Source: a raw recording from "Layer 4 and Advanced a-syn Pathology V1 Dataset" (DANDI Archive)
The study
Alpha-synuclein preformed fibrils, which seed Lewy-like aggregates, were injected into mouse primary visual cortex (V1). Neuronal calcium was then imaged in vivo, in layer 4 at 3-6 months and in other mice at an advanced stage of pathology. The files do not say whether this mouse got fibrils or was a control.

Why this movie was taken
It is one of many runs collected to follow V1 activity, not chosen for what it shows. A live Scnn1a-Cre:GCaMP8s mouse was imaged by two-photon 4 months after injection, in a run labelled DG (read as drifting gratings); stimulus times are not stored. GCaMP8s, mainly in layer 4 excitatory neurons, brightens when they fire and does not label aggregates. Left: fluorescence, fixed contrast. Right: dF/F of the same field against each pixel's 30th percentile in this clip, black 0% to white +61%; fine speckle is noise, embossed edges are tissue motion. Raw imaging was 10 Hz; four frames are averaged, so frames are 0.4 s apart and brief events are blurred. The 59.6 s clip is an excerpt (raw frames 694-1293 of 1500), rigidly aligned and lightly smoothed. Scale and orientation are unknown.

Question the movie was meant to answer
Which cells, if any, change in calcium signal during the visual stimulation run, when, and how are such changes distributed over the field and time?

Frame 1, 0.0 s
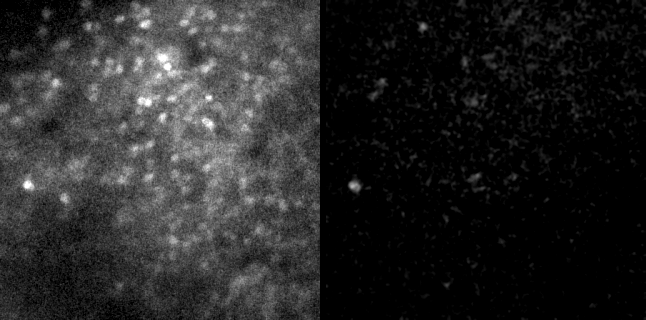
The cells here are mainly layer 4 excitatory neurons of mouse visual cortex, packed as small round somata in a hazy glow that probably comes from their dendrites, axons and out-of-focus neighbours. In V1 generally, these neurons receive thalamic input from the eye and pass it on within the cortex. When they spike, voltage-gated channels admit calcium, which binds GCaMP8s and brightens it; the signal then decays as calcium is pumped out and the sensor releases it. Drifting gratings normally drive subsets of cells according to orientation, direction and receptive field position. The study asks whether seeded alpha-synuclein disturbs this activity, but this mouse's treatment is unknown and aggregates are not visible.

The excerpt opens mid-run with the population mostly quiet. One soma near the left edge stands clearly above its own baseline, so it has probably fired just before or during this frame; a few others, including one near the upper edge and a pair on the upper left, are raised more weakly. The brightest cluster, in the upper centre, shows little rise, so its brightness probably reflects sensor expression, resting calcium or focus rather than a current burst. Activity is therefore sparse and scattered, and without stimulus times it cannot be called visually evoked.

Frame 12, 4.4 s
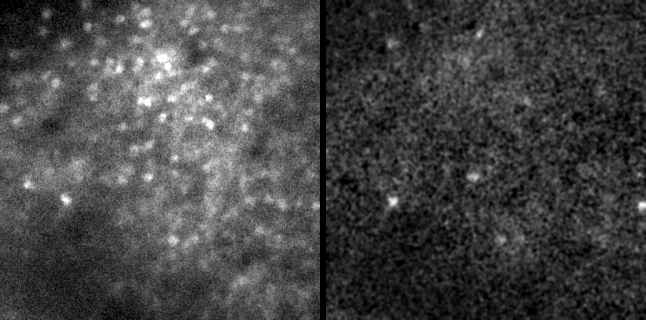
Activity passes from one sparse set of neurons to another, and late in the interval the whole tissue brightens. The left-edge soma holds its level to about 1.6 s and fades to near baseline by 2.8 s. In earlier V1 recordings GCaMP8s fell by half in a median of about 0.14 s after a grating ended (PMC10060165), so this soma probably kept spiking into the second second before calcium was cleared. Meanwhile a soma near the centre is up by 0.4-0.8 s and stays raised to 4.4 s, so it probably fired repeatedly. A lower-central cell joins at 1.6 s and later weakens, a right-edge cell strengthens from about 2.0 s, and a soma to the upper right of the central one is raised from 2.0-2.4 s. The first soma's lower-right neighbour rises only from 3.6 s and is strong now, so nearby cells need not fire together.

The haze between somata rises at 3.6 s, drops at 4.0 s and is higher still at 4.4 s. This could be shared input or an arousal change driving many dendrites and axons. A focus shift is less likely, because the somata keep their contrast and position. Uniform stray screen light is also unlikely, because the dim lower-left tissue gains far less light than the bright tissue. Without stimulus times, neither change can be tied to a grating.

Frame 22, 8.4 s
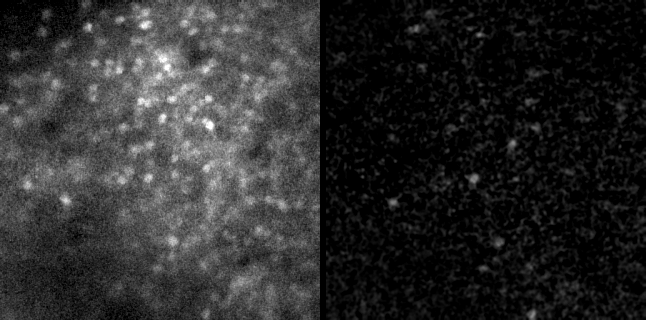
A changing set of neurons carries the activity, with firing staggered from cell to cell. Two somata dominate. The central soma, already raised, steps up at 4.8 s and again at 5.6 s, then declines over the next few seconds, which supports repeated firing with fresh bursts. The left-edge soma's lower-right neighbour climbs over the same seconds to an equally strong plateau at about 4.8-6.0 s and then fades more steadily, so the two were active together without matching step for step. A soma to the central one's upper right, weakly raised before, jumps at 5.6 s, peaks near 6.0 s and is low by 8.4 s, while a cell between them stays raised from about 6.8 to 8.0 s. The right-edge cell peaks at 4.8 s and fades by about 7 s, and one at the lower edge appears at 7.6 s. Such staggering could reflect different tuning or spontaneous firing.

The haze falls, recovers and falls again, so the earlier brightening was part of a fluctuation, not a lasting shift. Shared neuropil activity could cause this, while cell contrast gives little sign of a focus change. By 8.4 s tissue and cells are dim together, so part of the final somatic drop may be shared rather than each cell falling silent.

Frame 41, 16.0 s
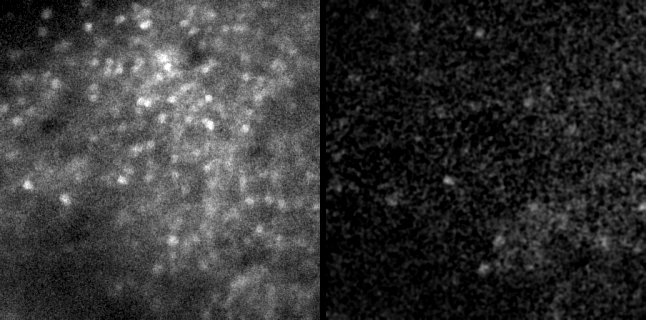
Individual neurons mostly fire in separate episodes, with one brief moment of shared recruitment. At 9.2 s an upper-edge pair, a second upper cell, a left-of-centre cell and the cell above right of the central soma all rise at once. They fall back unequally by 10.0 s, so shared input may have touched several cells. The central soma peaks again at 10.4-10.8 s, then fades slowly and reaches baseline only at about 15.6 s. Clearance alone takes a fraction of a second after V1 responses with this sensor (PMC10060165), so it probably kept spiking at a falling rate. The lower-central cell stays raised throughout, with peaks near 13.2 and 14.8 s, and declines by 16.0 s; calcium held up this long needs repeated spiking. The upper-edge pair weakens after about 12.4 s, while the second upper cell is strong from 13.2 to 15.6 s. The central soma's left neighbour is raised at 11.6-13.2 s, low at 13.6-15.2 s and active again at 16.0 s, which suggests two separate bouts.

The haze rises mainly in the upper and right tissue at 12.0 s, collapses by 12.4 s, rises briefly at 13.2 s, then returns toward the lower right at 16.0 s. This shifting pattern fits local neuropil activity, though uneven focus change or motion remains possible. Several somata stay bright when the haze is lowest, so their signals are not simply shared with it. No regular rhythm that might mark gratings is evident.

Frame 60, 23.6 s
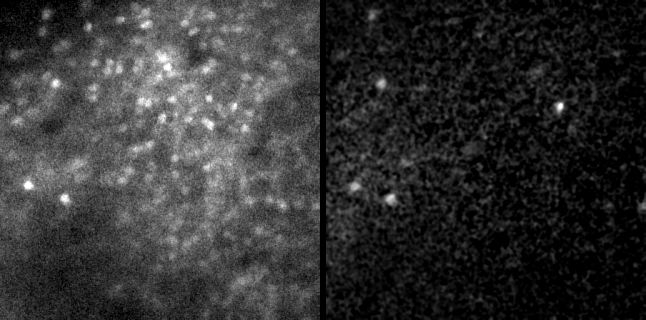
A local group of neurons on the left becomes active together, the clearest clustered event so far. At 20.8 s, within one frame, an upper-left soma, a cell to its right and a cell above the left-edge pair jump from near baseline, and the lower member of that pair surges. All are still strong at 21.2 s. Haze rises around them while the lower-right tissue stays lower, so shared local input is plausible, although uneven focus change could add to the haze. By 21.6-22.0 s the haze and two of these cells have dropped, but the upper-left soma and the pair's lower member fade over seconds, suggesting larger bursts or further spikes.

The left-edge pair is raised at most times from 16.8 s onward, probably through repeated firing. Its weakening at 18.4 s coincides with a field-wide dip, so it need not be a pause. The pair's relative strength also changes, so shared activity is not identical firing.

Elsewhere, a lower-right cell begins to rise at 16.4 s, peaks at 16.8-17.2 s and fades by about 21 s, a cell in the upper right flashes at 16.8 s, and a cell right of centre jumps at 23.6 s. None can be assigned to a grating.

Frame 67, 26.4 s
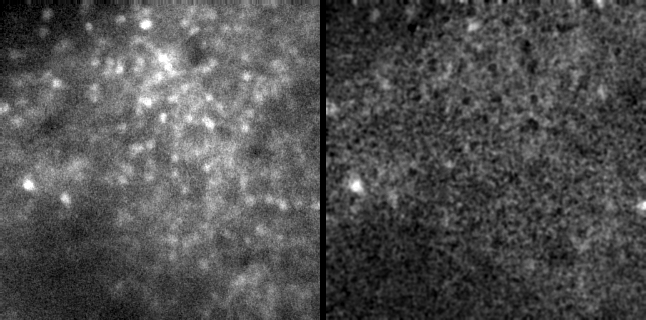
Firing passes to an upper-edge soma and a right-edge cell, and then the tissue as a whole brightens as the brain moves. The cell right of centre fades from 23.6 s and is lost by 25.6 s, consistent with a burst followed by a few late spikes. The upper-edge soma rises at 24.8 s, peaks at 25.2-25.6 s and is weaker by 26.4 s, while the right-edge cell, active in earlier bouts, fires again from 25.2 s. The left-edge soma strengthens as its lower-right neighbour weakens, so this pair, active together earlier, now diverges.

The haze collapses at 24.0-24.4 s, rises sharply at 25.2 s, then climbs to its highest level of this interval at 26.4 s, mainly in the upper and right tissue. At 26.4 s the field is displaced and the top edge is smeared by alignment, which shows real movement. Several somata appear as dark spots, yet their light has not fallen: they gain about as much as the tissue around them, which is a smaller share of their brighter baseline. They are therefore quiet cells within a brighter neuropil, and lost focus is at most a small part. Movement and arousal can raise V1 activity, so real neuropil input probably contributes, but behaviour is not recorded here.

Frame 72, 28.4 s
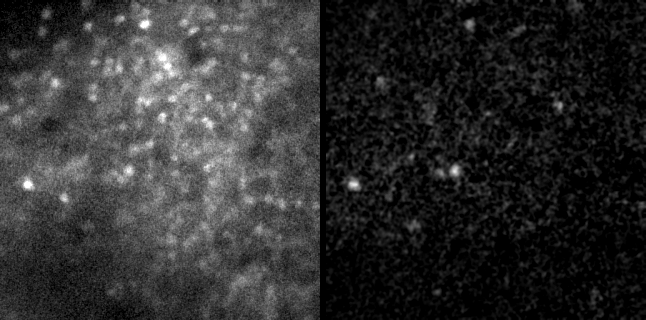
Two neighbouring somata left of centre now fire in sequence, while the tissue-wide brightening ends. The left member emerges at 27.2 s and both are raised at 27.6 s. By 28.0 s the right one jumps well above its partner, suggesting a stronger burst or more spikes. The pair may share input, but the lag and unequal strength argue against identical firing. The left-edge soma stays strong throughout, which needs continued spiking, whereas the right-edge cell fades by 27.6 s. An upper-left soma peaks around 27.2-27.6 s then declines, and the cell right of centre that fired at 23.6 s begins a second bout at 27.6-28.0 s.

The haze peaks near 26.8 s, stays high to 27.2 s, eases, then collapses across the field by 28.4 s. The brain is displaced again at 26.8 and 28.0 s, so movement accompanies this whole episode. The dark cell-shaped spots vanish as the haze goes, because the light of those quiet somata falls back by about as much as the surrounding tissue. A fall in neuropil input explains this better than cells returning to focus, although movement blur may add a little. The active somata still stand out without the haze, so their calcium rises are not just shared glow.

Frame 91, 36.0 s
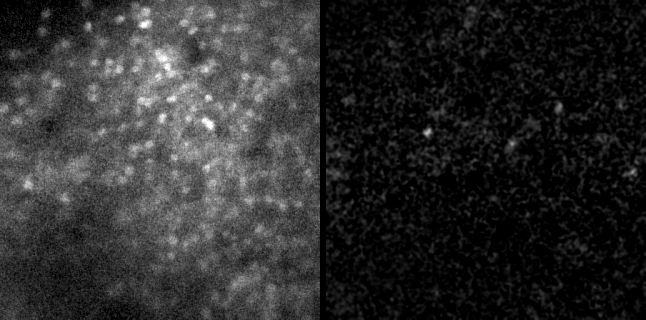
The population becomes sparser, with firing passing to a few well-separated neurons. The left-edge soma drops by 29.6 s and is nearly at baseline by 30.8 s, ending its long active spell. The right member of the neighbouring pair fades more gradually, probably through a few late spikes. A lower-edge cell peaks at 29.2 s, weakens, recovers partly at 31.2 s and fades over the next few seconds. The cell right of centre that began its second bout at 27.6-28.0 s peaks near 29.2 s and again near 31.2 s before sinking by 34.8 s. Both stay bright against low haze, so their rises reflect their own calcium, and the second humps suggest renewed spiking.

At 32.0 s haze returns mainly in the upper left, with several upper somata and a left-of-centre cell raised. Local shared input could explain this brief episode, but focus change is possible; by 32.4 s most of the haze has collapsed. The left-of-centre cell falls to low levels by 32.8-33.2 s, rises again at 34.0 s and peaks at 35.6 s, which suggests separate bouts. A cell nearer the centre is clearly active from 33.6 s. All these cells ease by 36.0 s as the haze falls, so that last drop may be partly shared.

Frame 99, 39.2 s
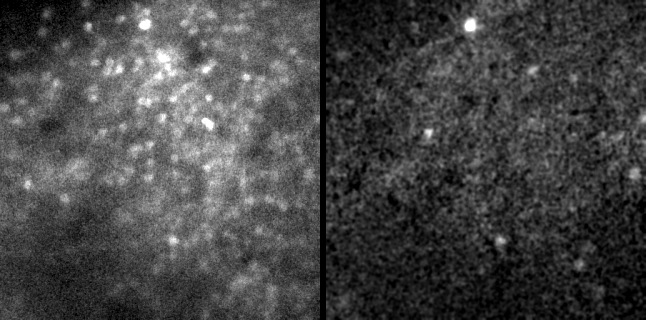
Firing is recruited at new sites, ending with one of the strongest single-cell events so far. An upper-edge soma stands at baseline at 38.0 s, is clearly raised by 38.8 s and reaches the top of the dF/F range by 39.2 s. GCaMP8s rises quickly after a spike, so this continued climb suggests a burst still adding calcium. A faint thin line running from the soma could be a calcium-filled dendrite, but it is barely above noise.

A lower-central cell emerges at 37.2 s, strengthens at 37.6 s and stays raised to 39.2 s, probably through repeated spikes, while a lower-right cell peaks near 38.0 s and weakens. The right-of-centre cell is lost by 38.8 s.

The field nearly blacks out at 36.4 s, with cells and haze dimming together, so the left-of-centre cell's dip and return partly reflect a shared change. Haze at 39.2 s is broad but modest, far below the upper-edge soma's own rise.

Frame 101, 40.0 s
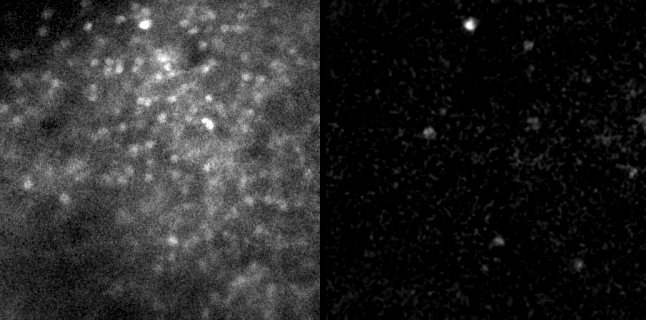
The upper-edge neuron's burst outlasts a collapse of the shared background, which confirms that its calcium rise is its own. Haze falls sharply by 39.6 s and again by 40.0 s, leaving a faint remnant, while this soma stays near the top of the range and eases only slightly at the end. It has probably stopped adding calcium, or is firing less, and clearance has begun. The thin line beside it is gone by 39.6 s although the soma is still strong, which weakens the dendrite reading.

The left-of-centre, lower-central and lower-right cells remain raised but dim by 40.0 s. Because the haze dims too, that drop need not mean that they stopped firing. A soma to the right of the upper-edge cell, already raised at 39.2 s, is now almost gone, so its bout is ending. Another right of centre is faintly raised from 39.6 s and may have just spiked.

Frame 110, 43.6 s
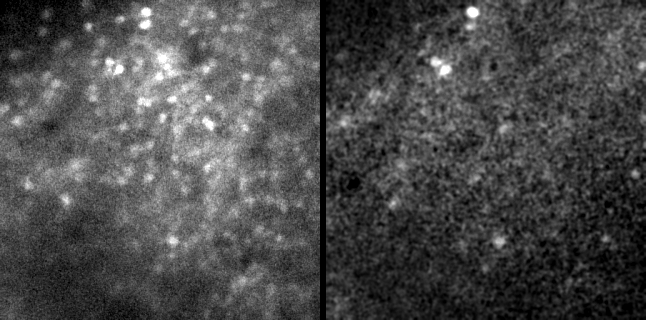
A burst of near-synchronous firing ends a quieter spell. The upper-edge neuron stays strong to about 41.6 s, then drops markedly by 42.4 s, consistent with calcium clearance once its burst ended. Its neighbour just above shows by 43.2 s and reaches the top of the dF/F range by 43.6 s, so firing passes between adjacent cells. Two touching somata left of the bright upper cluster jump from near baseline between 43.2 and 43.6 s, suggesting shared input within one 0.4 s frame, though blur hides their order. The left-of-centre cell brightens again at 41.2 s and is lost by 42.4 s, while the lower-central cell stays raised, probably by repeated spiking.

Haze also rises from 43.2 to 43.6 s, mainly in the upper tissue. The left-edge soma turns dark against it, but only because it is silent now and its reference level was set by long earlier activity; its light has not dropped and the field has not shifted. The haze is therefore more likely neuropil input than lost focus. The three strongest rises far exceed it, making bursts the likelier explanation; a shared drive such as arousal or a stimulus is possible but untestable here.

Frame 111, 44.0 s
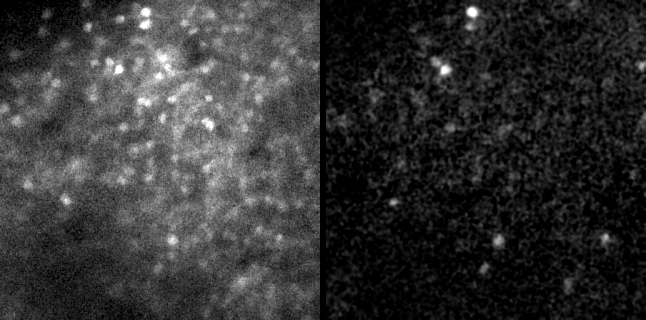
The two touching somata, which rose together, now diverge. The lower-right member stays near the top of the dF/F range, while its partner falls to a modest level within one frame. Both lost the same background, so the unequal drop is probably the cells' own: the partner fired a shorter burst and is clearing calcium, while its neighbour probably kept spiking or had a larger load. Shared input may have started both, but it did not hold them in step. The soma just above the earlier upper-edge neuron also remains at the top of the range.

Haze collapses across the field, so the 43.6 s brightening was brief, as a fall in neuropil input would make it. A lower-right soma strengthens against this fall, which points to fresh spiking, while fainter cells near the lower edge and in the centre may simply be unmasked. The lower-central cell stays raised. The dark left-edge soma no longer stands out, but with its surroundings now at baseline no firing can be read from that.

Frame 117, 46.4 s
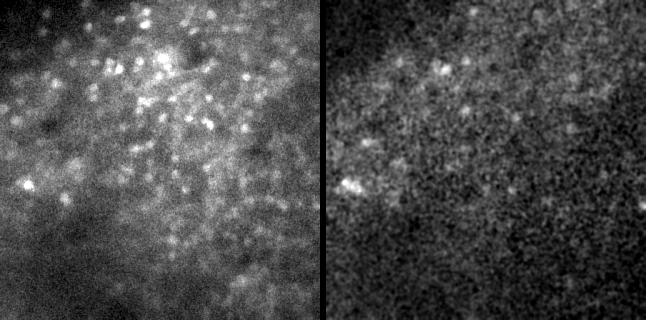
The earlier bursts wind down and firing shifts to the left side of the field. The soma above the earlier upper-edge neuron falls from the top of the dF/F range after 44.4 s to faint by 45.6 s, as expected when spiking stops and calcium is cleared. The brighter touching soma fades more gradually to 45.6 s, so it may have added late spikes. The lower-central cell drops out by 45.2 s, ending its long active spell.

The left-edge soma becomes active again. Its light climbs steadily from about 44.8 s, but it emerges above its own reference level only at 45.6 s and is strong by 46.0-46.4 s. A ramp lasting over a second suggests successive spikes rather than one burst. A second peak beside it at 46.4 s could be an adjoining cell or a slight shift of the soma. The right-edge cell also returns at 46.0-46.4 s.

Haze rises at 44.8 s, collapses, then returns at 46.0-46.4 s, mainly in the upper and left tissue. The touching pair brightens with it, and its upper-left member rises well beyond its surroundings, nearly as far as at 43.6 s, so it probably fired again. Smaller rises in other upper somata may be shared neuropil input.

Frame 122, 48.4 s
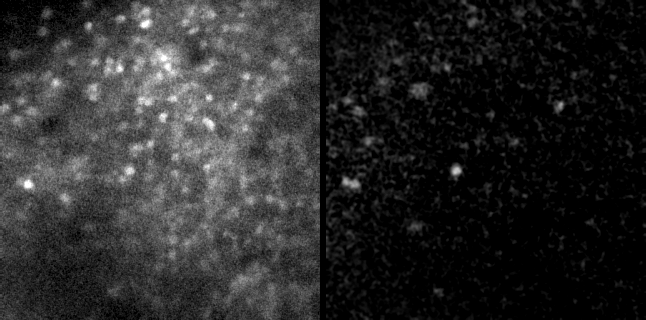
Firing stays sparse as it passes from the left-edge neuron to a soma farther right, left of centre. The left-edge soma stays near the top of the dF/F range to 47.2 s, then weakens through 48.4 s, probably because its burst ended and calcium is being cleared. Its second peak merges with it, then separates again and persists at low haze, which favours an adjoining active cell over a brief shift of the soma.

The left-of-centre soma, the one that burst at 28.0 s, is absent at 47.2 s, strong at 47.6 s and still bright at 48.0 s as haze falls, so it fired its own burst. Just above and to its right, a small compact signal between two other somata is raised at 46.8-47.2 s and fades by 48.0 s, so a small cell or process there was briefly active. A soma higher on the left flares at 47.6 s and drops by 48.0 s, when its lower-right neighbour shows. The cell right of centre that fired at 23.6 and 28-32 s also jumps at 48.0 s, while the right-edge cell has faded.

Haze rebounds at 47.6 s, then collapses by 48.4 s. The final dimming of all these cells may therefore be partly shared, through less neuropil input.

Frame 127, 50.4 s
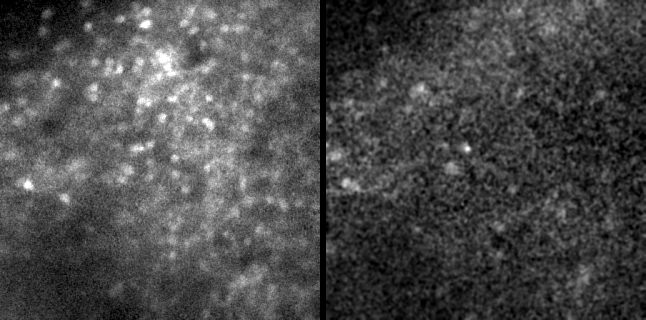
The population falls nearly silent, then the whole tissue brightens within one frame. The cell right of centre still stands out strongly at 48.8 s and is almost lost by 50.0 s, while the left-of-centre soma fades over the same period, probably with a few late spikes as the bursts end. The left-edge pair stays faintly raised even at the lowest haze, so it is probably clearing slowly or firing occasional spikes.

At 50.4 s haze jumps, mostly in the upper and right tissue, and the compact signal just above and to the right of the left-of-centre soma returns. It fills the gap between two neighbouring somata, exactly where it appeared at 46.8-47.2 s, so a small cell or process that fires repeatedly is the likely source. The field is not displaced at 50.4 s, which argues against brain movement as the cause of either change. The left-of-centre soma and an upper-left one brighten modestly with the haze, which need not mean new spikes. Arousal-linked neuropil input could raise the haze, but arousal is not measured.

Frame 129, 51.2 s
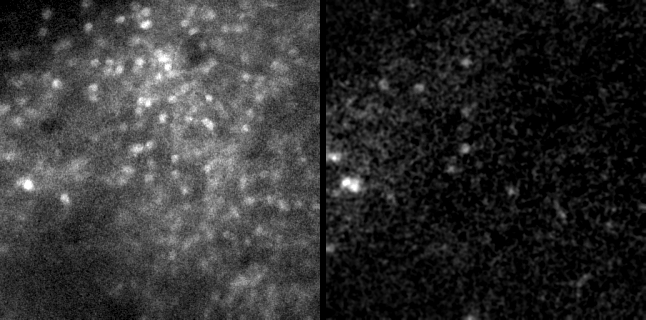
The left-edge pair fires again as the tissue-wide brightening ends. Both adjoining peaks climb from modest at 50.4 s to near the top of the dF/F range by 50.8 s, and stay there at 51.2 s although the surrounding haze has fallen. Fresh bursts in both cells are therefore likely, perhaps from shared input, though optical overlap could make one cell's rise look shared. A soma just above them also strengthens, making this a small local cluster.

The compact signal between the two left-of-centre somata stays strong at 50.8 s and persists, dimmer, after the haze collapses and those somata look separate again. Sideways motion alone therefore cannot explain it; a small cell or process probably fired and is now clearing calcium.

Haze collapses mainly on the right, leaving a faint remnant on the left, so neuropil input or focus changed unevenly. An upper-central soma and a lower-edge cell now stand out, through new spikes or unmasking.

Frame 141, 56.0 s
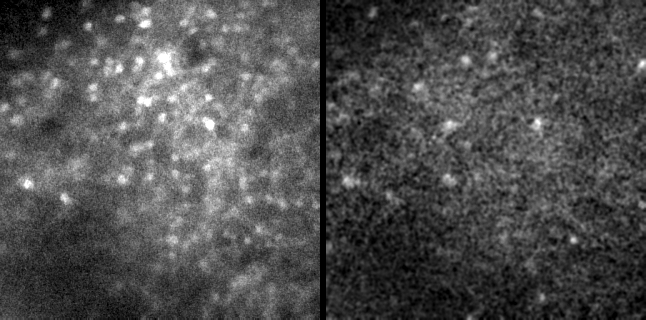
A group of upper neurons fires together, then falls out of step. At 52.0 s an upper-central soma, an upper-left one and a cell in the bright upper cluster are all strong, a cell between the upper-central soma and the compact left-of-centre signal rises, and local haze brightens while the lower-right tissue stays darker. The upper-central soma had begun to rise by 51.2-51.6 s, but the upper-left and cluster cells jump within one frame. Shared local input is plausible. By 52.8 s the haze is largely gone and the in-between cell has almost faded, while the upper-left soma stays strong to 54.4 s, probably through further spikes. The cluster cell also stays raised, so brightness there can report firing as well as expression.

The compact signal strengthens again and stays strong to 54.4 s; its round, steady shape favours a small cell. The left-edge pair diverges as its right member fades first. A lower-right cell is strongest around 53.6-54.4 s.

Broad haze returns at 53.6 s, with dark spots that mark quiet somata rather than lost focus, and again at 56.0 s. A cell at the upper right edge rises from 54.8 s, before that second brightening, so it is firing. A soma right of centre jumps with the haze at 56.0 s; this may be spikes, with slight movement adding to it.

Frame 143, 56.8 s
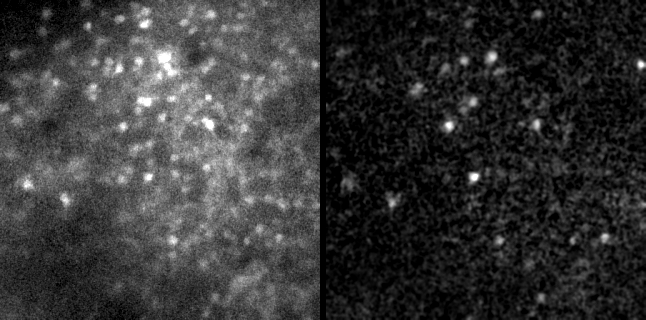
A scattered group of neurons fires nearly together, and the sharp fall in haze then shows that much of the rise belongs to the cells. The central soma, which carried much of the activity in the first 15 s, goes from near baseline at 56.0 s to the top of the dF/F range by 56.4 s and stays there at 56.8 s, so it probably fired a strong burst. Its left neighbour is raised at 56.0-56.4 s but falls by 56.8 s, so the two are not locked together. Several upper and left-of-centre somata also peak at 56.4 s, consistent with shared input, though haze may inflate that peak.

By 56.8 s the haze has collapsed, yet the right-of-centre soma still stands out, which favours spikes over movement for its appearance at 56.0 s, and the upper right-edge cell is still strong. Two lower-right cells strengthen too, while the lower-right neighbour of the left-edge soma flares and drops. Thin streaks near the upper-central soma mostly vanish with the haze, so they could be dendrites or motion edges.

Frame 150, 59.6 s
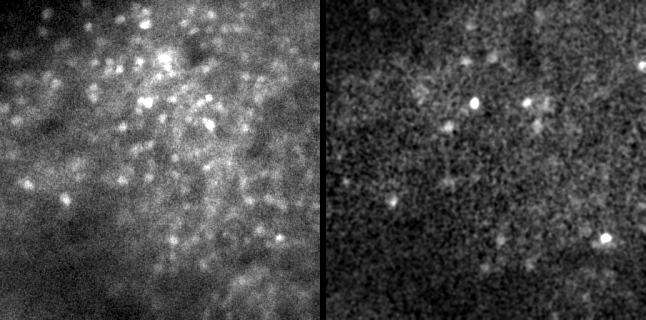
The group that fired together at 56.4 s winds down, while a lower-right neuron takes over as the strongest cell. The central soma dims stepwise to 58.8 s and is faint in the background by 59.6 s. This decline over about 2 s is slower than GCaMP8s itself usually falls in V1 (PMC10060165), so late spikes probably stretched it. The lower-right cell, silent since about 45 s, nears the top of the dF/F range by 57.2-57.6 s and stays there to the end, through low haze, so it probably kept spiking.

A soma above and right of the left-of-centre cell has been active since 56.4 s and reaches the top of the range at 59.6 s. Part of that last step is shared haze, so it continues a bout rather than starting one. One above the right-of-centre soma, weakly raised from 58.4 s, jumps at 59.6 s well beyond the haze returning across most of the tissue, so a fresh burst is likely there. Smaller rises, such as in the left-edge soma's lower-right neighbour, may be shared neuropil input.

The clip thus ends as it ran: sparse, shifting firing with brief clusters, not assignable to gratings or pathology.

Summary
Layer 4 excitatory neurons spike when input, in V1 generally thalamic and cortical, depolarises them. Calcium enters, GCaMP8s brightens, and the signal fades as calcium is cleared. Here activity was sparse and moved from cell to cell. A left-edge soma was raised at 0 s. A central soma peaked near 5.6 and 10.8 s, and burst again at 56.4 s. A left-side group became active within one frame at 20.8 s. The left-edge soma stayed strong near 26-28 s, fell to near baseline by 30.8 s, and ramped up again from about 44.8 s. An upper-edge neuron rose from baseline at 38.4 s to the top of the range by 39.2 s. Two touching somata rose together at 43.6 s and diverged by 44.0 s. Further clusters appeared at 52.0 and 56.4 s, and a lower-right neuron stayed strong from 57.6 s to the end. Diffuse haze repeatedly rose and collapsed, probably mostly neuropil activity. Many somata outlasted its collapse, so their rises were their own.

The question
The movie answers this partly. It shows which cells change, and when to within about 0.4 s: scattered somata across much of the field, several firing in more than one bout, with few strong events in the dim lower-left tissue, where weaker signal could hide them. The 40.0 s frame is clearest, because the upper-edge neuron stands far above low haze. The 20.8, 43.6-44.0, 52.0 and 56.4-56.8 s frames show brief clusters and unequal responses. The 26.4-28.0 s frames show the main confound, a tissue-wide brightening during clear brain movement. No regular rhythm was evident, and a spontaneous run from the same mouse also shows scattered firing and tissue-wide fluctuation of similar size. Without stimulus times, tuning or visual drive cannot be assigned, and treatment effects cannot be judged. The within-clip baseline could hide steadily active cells and delays the apparent onset in often-active ones.

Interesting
1. Adjacent cells start together but separate. The touching pair rose within one frame at 43.6 s, then one fell while the other stayed high. They may share input but differ in spike output or calcium handling. The divergence is fairly certain; shared input is a guess. Noise correlations across repeated gratings, with paired recording, could test it.

2. Some somata stay raised for seconds, such as the upper-edge neuron to about 41.6 s and the lower-right one to the end. GCaMP8s fell by half in a median of about 0.14 s after gratings in V1 (PMC10060165), so repeated spiking is likely; slow calcium clearance is possible, and a link to pathology is speculative. Full-rate traces with cell-attached recording, in fibril and control mice, could separate these.

3. Haze rises unevenly, often in upper tissue (26.4, 50.4 s). Most rises came without displacement or loss of cell contrast, and the dark spots are quiet somata that gain about as much light as their surroundings. This favours neuropil input, which in V1 layer 2/3 fluctuates coherently over at least 200 µm (PMC5519560). Confidence is moderate; movement at 26.4-28.0 s may have added some blur, and arousal is unmeasured. Running and pupil records, a calcium-insensitive red marker and volumetric imaging would test it.

